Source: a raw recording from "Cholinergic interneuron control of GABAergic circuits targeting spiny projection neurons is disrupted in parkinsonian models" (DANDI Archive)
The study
The authors ask how striatal cholinergic interneurons, which release acetylcholine, act through GABAergic interneurons on spiny projection neurons, and whether this circuit differs between healthy mice and mouse models of Parkinson's disease.

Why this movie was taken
It is one of many repeated trials, in several fields, slices and mice, collected to compare electrically evoked acetylcholine release in control and Parkinson's-model mice. This is a Parkinson's-model mouse (male C57BL/6; keywords list dopamine depletion): mouse 1, slice 1, field 1, trial 1. The striatum is imaged by two-photon microscopy (920 nm) in a live 280 µm sagittal slice. GRAB-ACh3.0 is a membrane sensor that brightens when it binds extracellular acetylcholine. Left: fluorescence, fixed contrast. Right: dF/F against the 3 s before the pulse, -20% (black) to +150% (white). The field is a disc 50 µm across; black corners and central dot are unscanned. 219 frames cover 0 to 11.2 s, about 51 ms each. A single electrical pulse is logged at 4.95 s, from a bipolar electrode outside the field. Frames are smoothed over 3 frames and in space, so onset is slightly blurred; flicker is photon noise. Motion and bleaching are uncorrected. Any drug in this trial is not stated. The recording was not chosen for what it shows.

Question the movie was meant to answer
Does sensor fluorescence change around the single pulse, and if so, when, where, how much and for how long?

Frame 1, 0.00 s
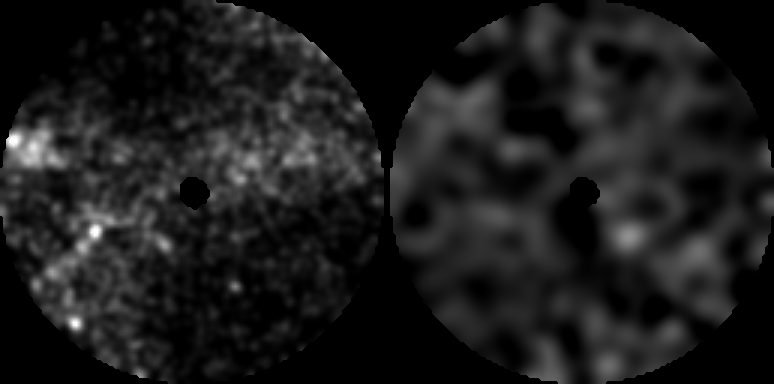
The striatal neuropil here is resting before stimulation, and its GRAB-ACh3.0 sensor shows no organised acetylcholine release. Brighter patches and a beaded, process-like thread mark membrane rich in sensor, probably neurites. Dimmer areas may be cell bodies or axon bundles with little sensor. Because brightness depends on both sensor density and bound acetylcholine, this image alone cannot give the resting transmitter level.

From other work, cholinergic interneurons are only 1-2% of striatal neurons, but they fire spontaneously and their dense axons supply most of the local acetylcholine. Acetylcholinesterase clears it quickly, and muscarinic autoreceptors restrain further release. Nicotinic receptors carry the signal to GABAergic interneurons, which inhibit spiny projection neurons, and to dopamine axons. Dopamine normally restrains cholinergic interneurons through D2 receptors, so losing it, as this Parkinson's model probably does, could alter release.

The single pulse at 4.95 s should depolarise cholinergic axons directly, and perhaps other fibres that drive them. The sensor will then report how much acetylcholine reaches its membrane and how long it stays.

For now dF/F sits mostly near baseline, with scattered patches rising or dipping without following the sensor-rich structures. Photon noise over dim membrane explains these better than local release.

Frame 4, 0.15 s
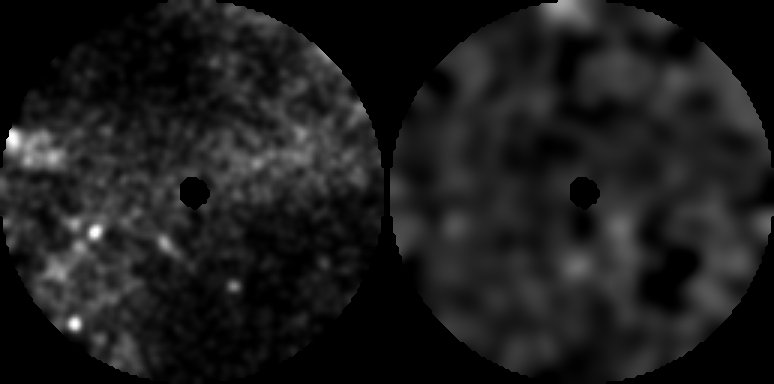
The striatal neuropil stays at rest, with no detectable acetylcholine transient in these 150 ms, almost five seconds before the pulse. The largest dF/F changes fall in the sensor-poor neuropil, where one patch fades and others rise or dip nearby without a consistent direction of spread. With so few photons there, and each frame sharing data with its neighbours through the smoothing, noise can drift and linger like this, so these are not release events.

The sensor-rich beads and the bright patch at the edge of the field hold their positions, so the tissue is steady, and none of them brightens in a sustained way.

This does not mean the cholinergic axons are silent. In other slice work these interneurons often keep firing on their own, but a steady tone would be absorbed into the baseline, and small releases from single varicosities could be hidden by this noise.

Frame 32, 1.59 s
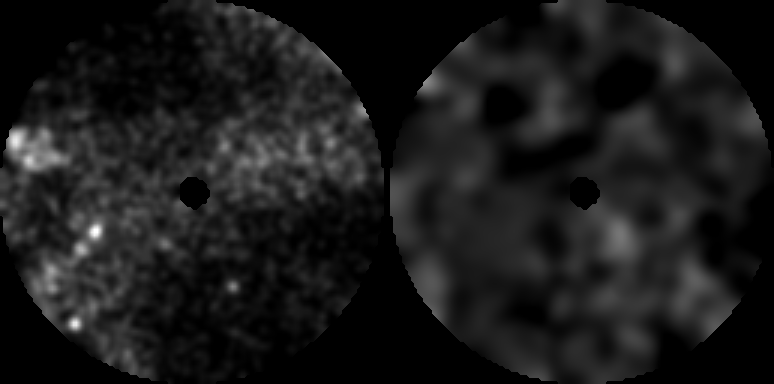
The striatal neuropil remains at rest through the next 1.4 s, with no release event that the sensor can resolve. Patches of raised or lowered dF/F replace one another within about a quarter of a second, mostly over sensor-poor membrane, and none grows, spreads or stays in place as a pool of acetylcholine should. The sensor-rich band, beads and edge patch keep their positions. The short process near the centre looks fainter by the end, but it is so small that noise or a slight focus shift could explain this.

The field as a whole is not quite flat: it starts about 4% above the later baseline and settles to it over the first second. The brightest bead fades along with the neuropil, and control and Parkinson's-model recordings from other mice open with a similar small decline, so early bleaching is likelier than falling acetylcholine tone.

If the cholinergic axons are firing spontaneously, their release is probably too steady, or too small and local, to stand out. A synchronous burst should instead lift fluorescence across many structures at once, and none appears here.

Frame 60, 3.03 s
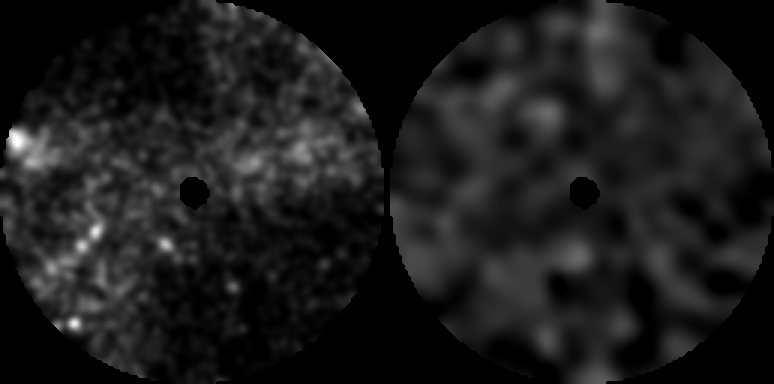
The striatal neuropil is still at rest, about two seconds before the pulse, with no resolvable acetylcholine release. Small dF/F rises and dips keep replacing one another, mostly over sensor-poor membrane, and none persists or spreads. The sensor-rich band, the beaded thread and the edge patch stay in place without a sustained rise.

The short process near the centre, faint at 1.59 s, is visible again by 1.85 s, fades around 2.6 to 2.8 s and is clear again now. It was therefore not lost, and this repeated flicker fits photon noise or slight focus movement. Release from a single varicosity could also brighten it briefly, but one small structure at this noise level cannot show that.

Most of this interval lies inside the baseline window, so dF/F averaging near zero is partly built in. The useful evidence is that no synchronous rise across the field stands out, so any spontaneous firing of cholinergic axons remains below what this recording can resolve.

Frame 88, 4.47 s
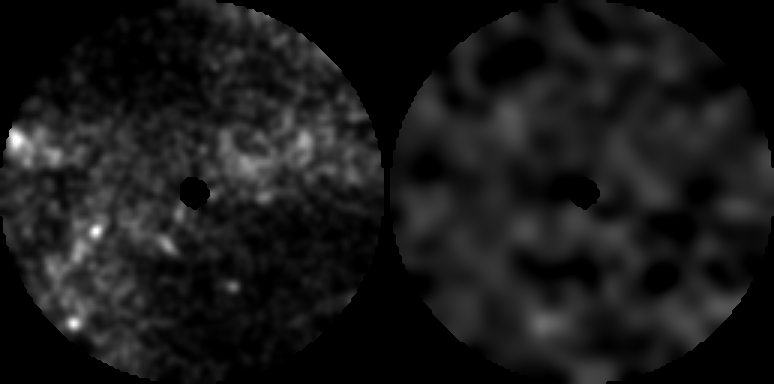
The striatal neuropil stays at rest until about half a second before the pulse, with no acetylcholine release the sensor can resolve. Over the sensor-poor membrane, a patch of raised dF/F at 4.01 s has largely given way to a dip by 4.21 s, and others turn over just as fast without spreading, as photon noise would. The bead near the field's lower edge dims at 4.01 s and recovers by 4.21 s, while the short process near the centre varies in brightness but holds its place, so neither shows a lasting change.

The cholinergic axons have therefore produced no visible synchronous burst in the 4.5 s so far. Such a burst could have depleted vesicles or engaged muscarinic autoreceptors and so weakened the evoked release, though ongoing firing too small to see could still do this. A rise shared across sensor-rich and sensor-poor membrane and locked to 4.95 s would stand out clearly from this background.

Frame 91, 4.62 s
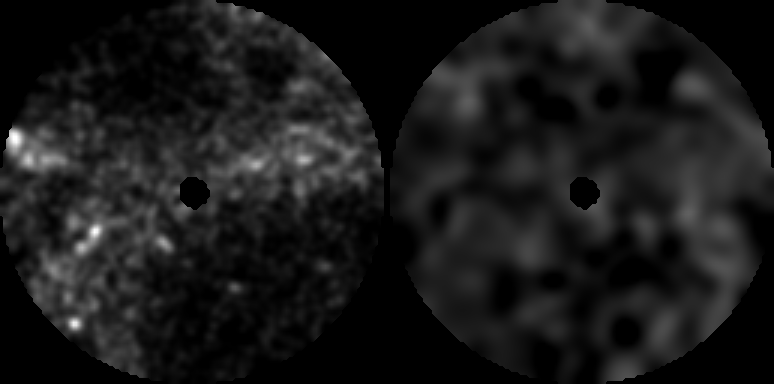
The striatal neuropil is still at rest about a third of a second before the pulse, and its cholinergic axons show no release that the sensor can resolve. Weak dF/F patches beside the unscanned centre and toward one edge of the field rise while neighbouring ones dip. They change shape from frame to frame and remain as small as the earlier flicker, so photon noise is the likeliest cause.

Within the sensor-rich band, a loop-like arrangement of membrane at 4.47 s looks more like a streak by 4.62 s, but the band as a whole does not brighten. Noise or a slight focus shift would explain this better than acetylcholine binding. The beaded thread, the short process and the edge patch keep their places.

The three-frame smoothing reaches only about 50 ms, so these frames cannot contain any of the evoked response and are a clean pre-pulse reference.

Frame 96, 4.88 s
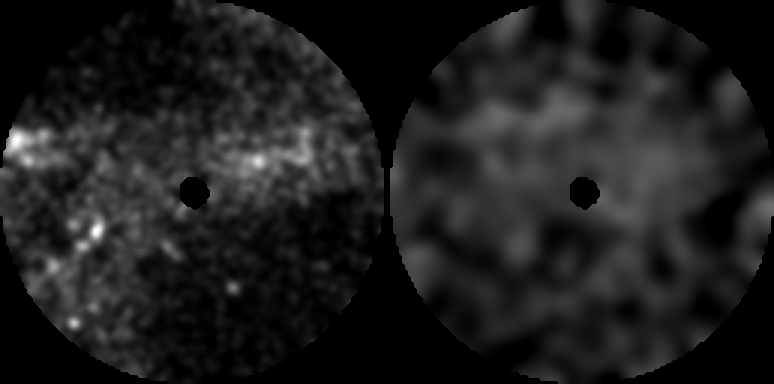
The striatal neuropil is probably showing the first trace of evoked acetylcholine release. Through 4.83 s its cholinergic axons stay quiet as far as the sensor can tell: one patch of raised dF/F peaks near 4.68 s and fades within about 0.1 s, like earlier noise. At 4.88 s a weak, continuous rise then spans the centre of the field, covering part of the sensor-rich band and the dimmer neuropil around it.

This frame precedes the logged pulse by about 70 ms, but three-frame smoothing mixes in the next frame, which probably spans the pulse. The rise is therefore more likely evoked signal blurred backward than spontaneous release. Its central bias need not mark a release site: if the scan spirals inward, the centre is sampled last and would show the response first.

A shared rise fits many varicosities firing together, but a single frame cannot rule out a spontaneous burst or noise; sustained growth in the next frames would.

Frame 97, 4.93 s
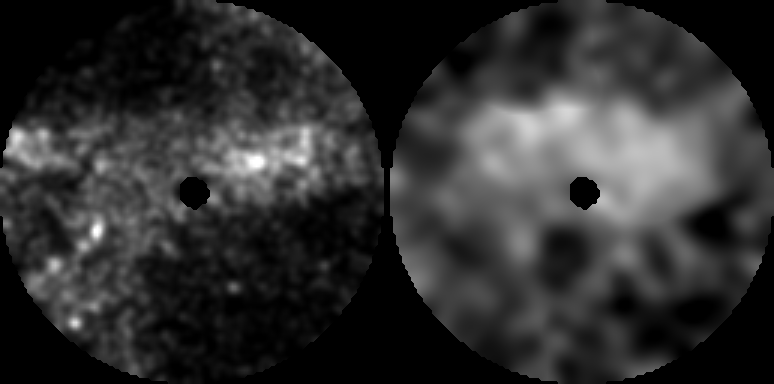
The striatal cholinergic axons have now released acetylcholine together: the weak central rise at 4.88 s strengthens within one frame into a broad increase in GRAB-ACh3.0 signal, far above the earlier flicker. Across the responding central neuropil dF/F reaches roughly 70-100%, and the sensor-rich band brightens in raw fluorescence too. This growth supports evoked release over noise. The label is still 20 ms before the logged pulse, but this frame's scan probably spans it, and smoothing adds the next frame, so exact latency is unreadable.

The response looks uneven. It fills the band and the neuropil around it and appears to spare the dim areas on either side, including tissue just below the centre. Much of that contrast is display, because dF/F is damped where fluorescence is dim: in proportion to their own baseline these areas have already risen about 15-25%. They hold little sensor, perhaps because they are cell bodies or axon bundles, but they are not silent. The outer neuropil, beads and edge patch lag. The same centre-first order appears in control and Parkinson's-model fields from other slices, so scan timing explains it better than a central release site. The signal's breadth suggests many varicosities acting together rather than one spreading source.

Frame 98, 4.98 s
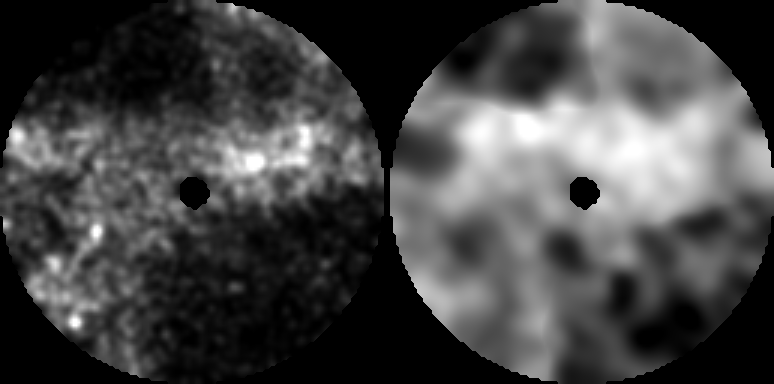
The striatal cholinergic axons' release now registers across most of the field. GRAB-ACh3.0 dF/F in the sensor-rich band and adjoining neuropil climbs from roughly 70-100% to about 100-140%, touching the display ceiling in places, so the local maximum may be underestimated. Neuropil toward the edges rises too, though the tissue around the beaded thread is only at about 25-70%. This late gain supports scan order and smoothing, rather than acetylcholine spreading outward, as the reason the centre led.

The response stays patchy. Dim areas above the band and below the centre still show pockets near or below baseline, but dF/F is damped and noisy there; averaged over each area, fluorescence is already about 40-50% above its own baseline. Acetylcholine therefore reaches the sparse sensor in them as well. The bright edge patch and one bead change little, by about 10% of their own brightness. Scan timing now explains this less well. Their fluorescence may come partly from internal sensor or autofluorescence that cannot report extracellular acetylcholine.

The signal is still rising, so clearance has not yet overtaken release and sensor binding.

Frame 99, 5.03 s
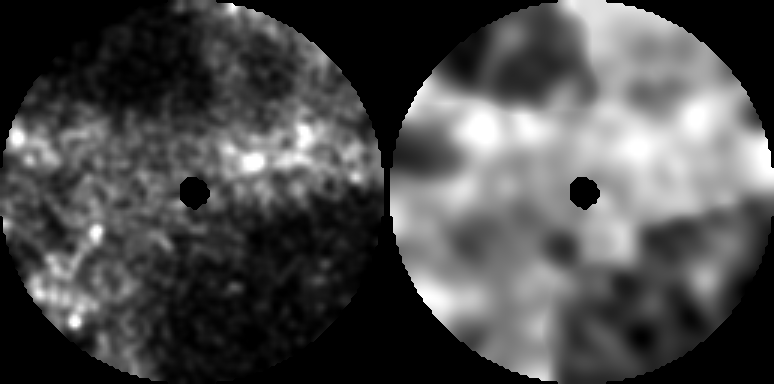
The evoked acetylcholine signal is now near its peak and more even across the neuropil. Averaged over the field, GRAB-ACh3.0 fluorescence is about 80% above baseline, with most responding areas at roughly 70-140% dF/F and spots at the display ceiling. The outer neuropil still gains, including that around the beaded thread and at both ends of the sensor-rich band. Meanwhile, parts of the band near the centre slip slightly. This fits scan order again: the centre began its response first and is levelling first. Early clearance by acetylcholinesterase could contribute.

This is the first frame whose smoothing should contain no pre-pulse data, so it reports the peak more faithfully.

The apparently weak areas now have sharp borders, which follow steps in resting fluorescence. The upper one, roughly 13 by 22 µm, is large for a single spiny neuron's cell body; the larger lower one may be several cells or an axon bundle. Their own fluorescence has risen about 55-60%, against roughly 85% in brighter neuropil, so they mark scarce sensor much more than missing acetylcholine. The edge patch and brightest bead still gain only about 10-15% of their own brightness, strengthening the case for signal that cannot sense extracellular acetylcholine.

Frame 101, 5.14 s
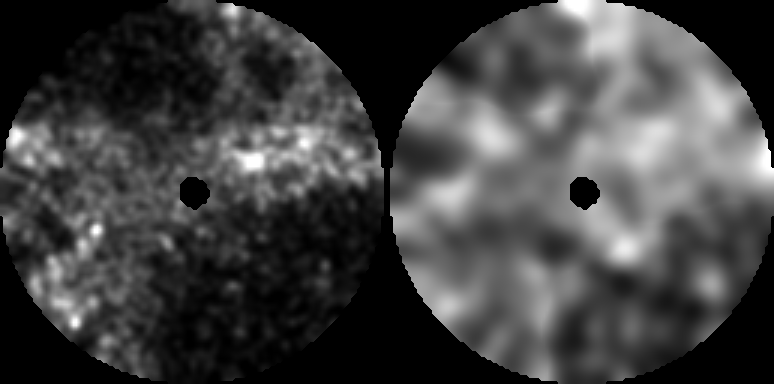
The striatal neuropil has passed its acetylcholine peak, and the sensor signal is starting to fall less than 0.2 s after the pulse. GRAB-ACh3.0 dF/F drops to roughly 50-100% across much of the responding tissue, stepwise over two frames and around the centre as well as toward the edges, so loss now outweighs new binding. Acetylcholinesterase and diffusion probably lower free acetylcholine, but the sensor's own unbinding also sets the pace, so the transmitter may be clearing faster than this. One pulse has evidently not driven prolonged release strong enough to hold the peak.

The fall is uneven: parts of the band, a small pocket below the centre and a spot at the field's rim stay high. The band's brightest spot has reached the ceiling of the raw display, so its apparent plateau cannot be read as held release.

The contrast with the dim areas is fading. Their own fluorescence is now about 55-75% above baseline, much like the brighter neuropil, which has fallen to about 60%. Sparse sensor there still reports the transmitter, and seems to start losing it slightly later.

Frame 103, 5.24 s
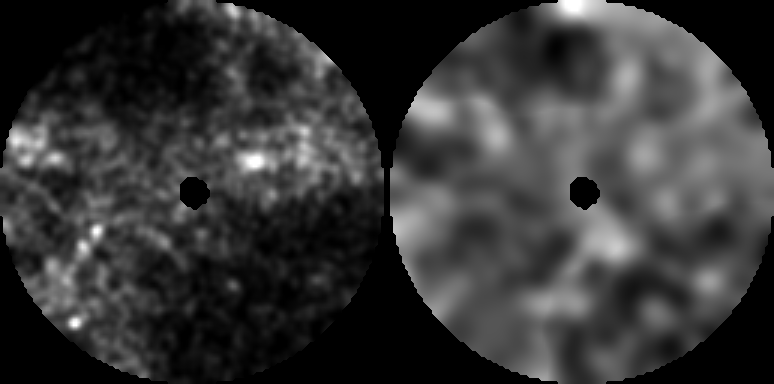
The striatal neuropil keeps losing its evoked acetylcholine signal, and about 0.3 s after the pulse GRAB-ACh3.0 dF/F is roughly half its peak, at about 30-60% over most responding tissue. The fall is broad and continuous over two frames. It is clearest along the sensor-rich band and the neuropil beside it, where the high patches flatten. A shared decline without a moving front fits acetylcholinesterase acting throughout the tissue. Diffusion and sensor unbinding contribute too, so this half-decay of a little over 0.2 s cannot be read as the enzyme's own rate.

The cholinergic axons show no second wave of release. A spot within the band is still near 80%, although half of it sits at the raw display's ceiling. The pocket below the centre remains near 110%, and the rim spot is still at the dF/F ceiling. Both lie over dim membrane where dF/F is noisy, but both have now stayed high for several frames, longer than the earlier flicker.

The beads stand out more as the neuropil around them fades, consistent with some fluorescence insensitive to acetylcholine. The field remains above baseline, so recovery is incomplete.

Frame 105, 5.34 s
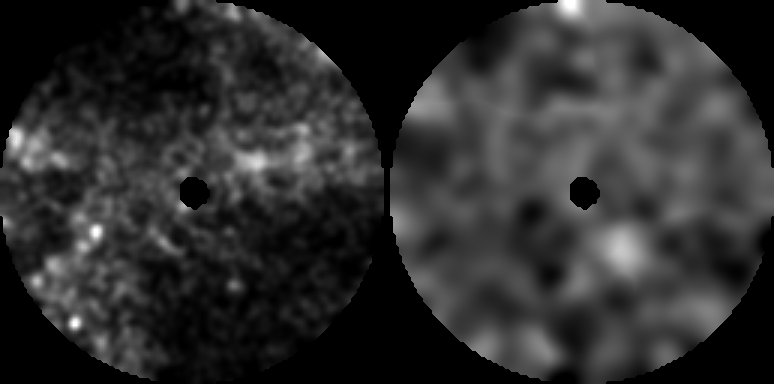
The striatal neuropil is still clearing its evoked acetylcholine signal, but more slowly. About 0.4 s after the pulse, GRAB-ACh3.0 dF/F has eased to roughly 20-40% over most responding tissue, and the brightest spot in the sensor-rich band has dimmed in raw fluorescence. A shrinking drop from frame to frame is expected when acetylcholinesterase, diffusion and sensor unbinding outpace a brief release. Their separate contributions cannot be resolved here.

The dim areas lag. Their own fluorescence is still about 45% above baseline, while the brighter neuropil has fallen to about 30%. Within them, the pocket below the centre holds near 110% as a rounded spot about 6 µm across, and the rim spot is still near the display ceiling. The pocket's raw fluorescence is roughly double its resting level and has been for several frames, more lasting than anything at rest, so photon noise alone is a poor explanation. Slower local clearance, hindered diffusion around cell bodies or fibres, or continued local release are possible; noise probably still exaggerates the size.

The cholinergic axons show no second field-wide release. Most sensor-rich neuropil remains above baseline, so recovery is still incomplete.

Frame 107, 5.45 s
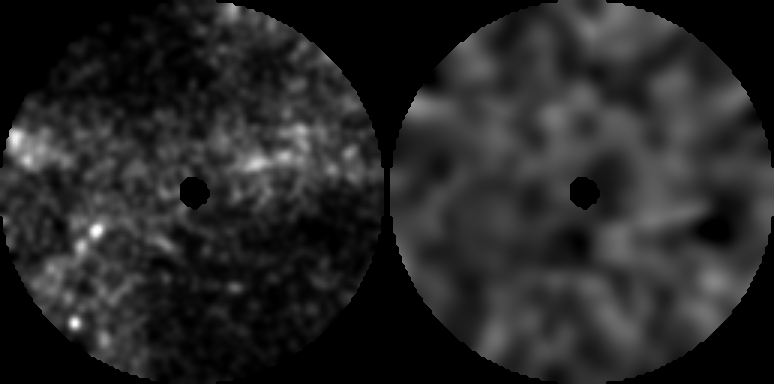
The striatal neuropil has cleared most of its evoked acetylcholine signal by 0.5 s after the pulse. GRAB-ACh3.0 dF/F eases to about 10-30% across most responding tissue, and the sensor-rich band dims slightly in raw fluorescence. The fall is small and shared, without a front, as expected when little bound acetylcholine remains to be lost. Slow sensor unbinding may account for some of this tail, so free transmitter could already be near its resting level.

The pocket below the centre drops from about 110% to 50% within 0.1 s and the rim spot falls with it, so neither is a site of sustained release. A neighbouring patch of equally dim neuropil sinks below baseline, a reminder of how noisy sensor-poor membrane is. Averaged over the whole dim areas, however, fluorescence is still about 35% above baseline, roughly twice the 15-20% left in brighter neuropil. That lag is shared over hundreds of square micrometres, which makes noise in one spot an insufficient cause; slower clearance or diffusion there is possible.

The cholinergic axons show no rebound release, and the field still averages about 20% above its pre-pulse level.

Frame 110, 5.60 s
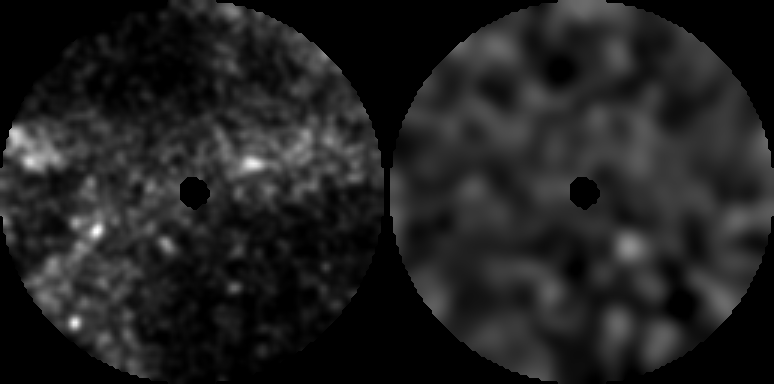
The striatal neuropil is nearly back to rest 0.65 s after the pulse, with GRAB-ACh3.0 dF/F slipping to roughly 5-20% over most of the field. The decline remains shared and has no front. Most of the evoked acetylcholine has therefore probably been hydrolysed or has diffused away, leaving a small residue that could be slow sensor unbinding or low lingering transmitter. At this level the tail is hard to separate from noise in any one patch, so it rests on the average across the field, still about 11% above baseline.

Beside the pocket below the centre, a rounded spot reaches roughly 70-80% by 5.55-5.60 s. The low baseline makes this dim membrane prone to such swings, so noise is likelier than renewed release.

The spot in the sensor-rich band looks brighter again: its raw fluorescence is nearly half above its own baseline, against about 20% in the membrane around it. It flickers by about 10% at rest, so a little extra local acetylcholine is possible but not shown. The cholinergic axons show no second field-wide release.

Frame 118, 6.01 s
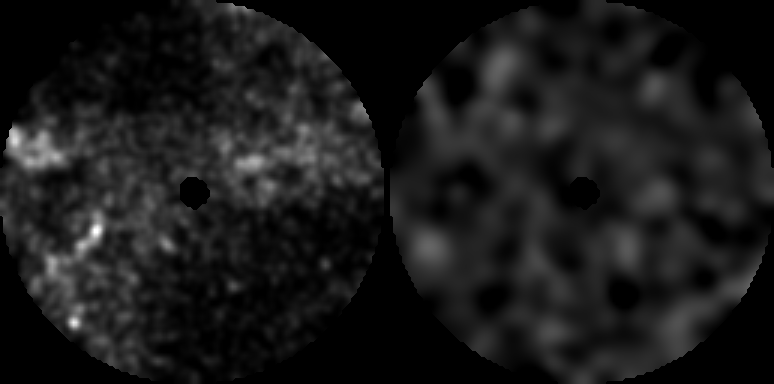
The striatal neuropil has returned to its resting level by about 1.06 s after the pulse, having cleared nearly all the evoked acetylcholine that the sensor can resolve. GRAB-ACh3.0 signal drifts down from about 11% above baseline to about 1% on average across the field, and the sensor-rich band dims slightly in raw fluorescence. What is left is a patchwork of small rises and dips much like the pre-pulse flicker, so any remaining tail is too small to assign to lingering transmitter or slow sensor unbinding.

The rounded spot beside the pocket below the centre largely dissolves by 5.65 s, and other weak spots come and go over the same dim membrane, which strengthens the noise reading for that spot. The dim areas as a whole have also lost their lag.

The cholinergic axons show neither a second release nor a clear field-wide drop below baseline. In other work these interneurons can pause after synchronous activation. A pause here could go unseen if resting acetylcholine barely occupies the sensor, so this does not show that firing continued.

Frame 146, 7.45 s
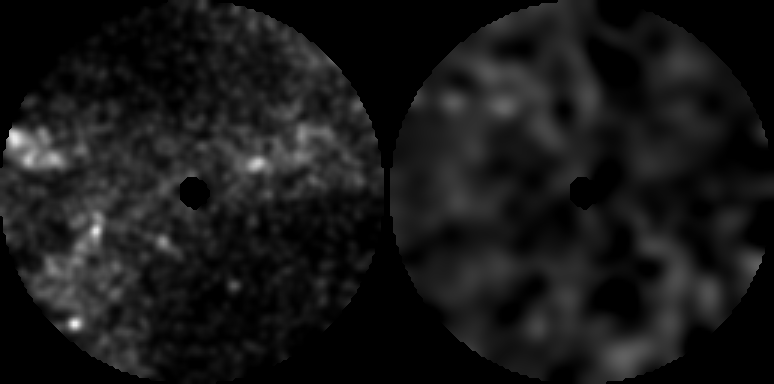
The striatal neuropil is at rest again from about 1.3 to 2.5 s after the pulse, with no acetylcholine signal left that the sensor can resolve. GRAB-ACh3.0 dF/F now scatters around a level close to zero, and small rises and dips are replaced from one sampled moment to the next, without spreading. An arc of raised dF/F above the centre at 6.27 s is gone by 6.73 s, and new spots near there at 7.45 s lie largely over dim membrane, so noise explains both.

The cholinergic axons show no delayed or rebound release. The field average does settle about 3% below its pre-pulse level. The beads and edge patch, which barely sense acetylcholine, fade by about as much, so slight bleaching is likelier than a pause in release, though a small pause could hide within it. One pulse therefore evoked a single transient, mostly over within about 0.7 s.

The beads, edge patch and sensor-rich band keep their places. A few per cent of bleaching is far too little to produce the evoked decline, which reflects falling sensor occupancy rather than bleaching or tissue movement. Flicker in the beaded thread and the band's bright spot stays within noise.

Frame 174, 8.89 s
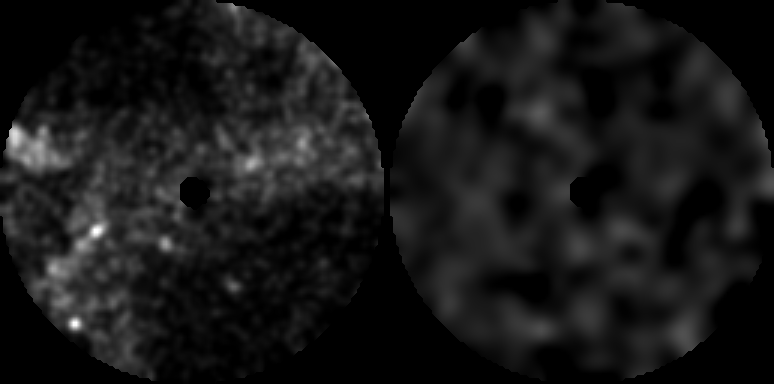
The striatal neuropil stays at rest from 2.5 to 3.9 s after the pulse, with no late acetylcholine release that the sensor can resolve. Over the dim neuropil above the centre, a raised patch at 7.71 s has mostly gone by 7.91 s, and weaker spots return nearby at 8.63 and 8.89 s. A streak below the centre at 7.71 s and a spot at the field's rim near 7.86 s, reaching about 80%, are just as brief. None spreads or becomes a shared rise, so noise over sensor-poor membrane remains the likeliest cause.

The sensor-rich band, beaded thread and edge patch keep their places. The field average stays about 3% below the pre-pulse level without recovering. The beads and edge patch share this offset, as slight bleaching would produce, whereas a pause in release should spare them and end. The cholinergic axons' ability to release again is a separate matter: vesicle depletion or autoreceptor inhibition could outlast the sensor signal, and only a second pulse would test that. Nor can this trial alone show whether the Parkinson's model altered release or clearance.

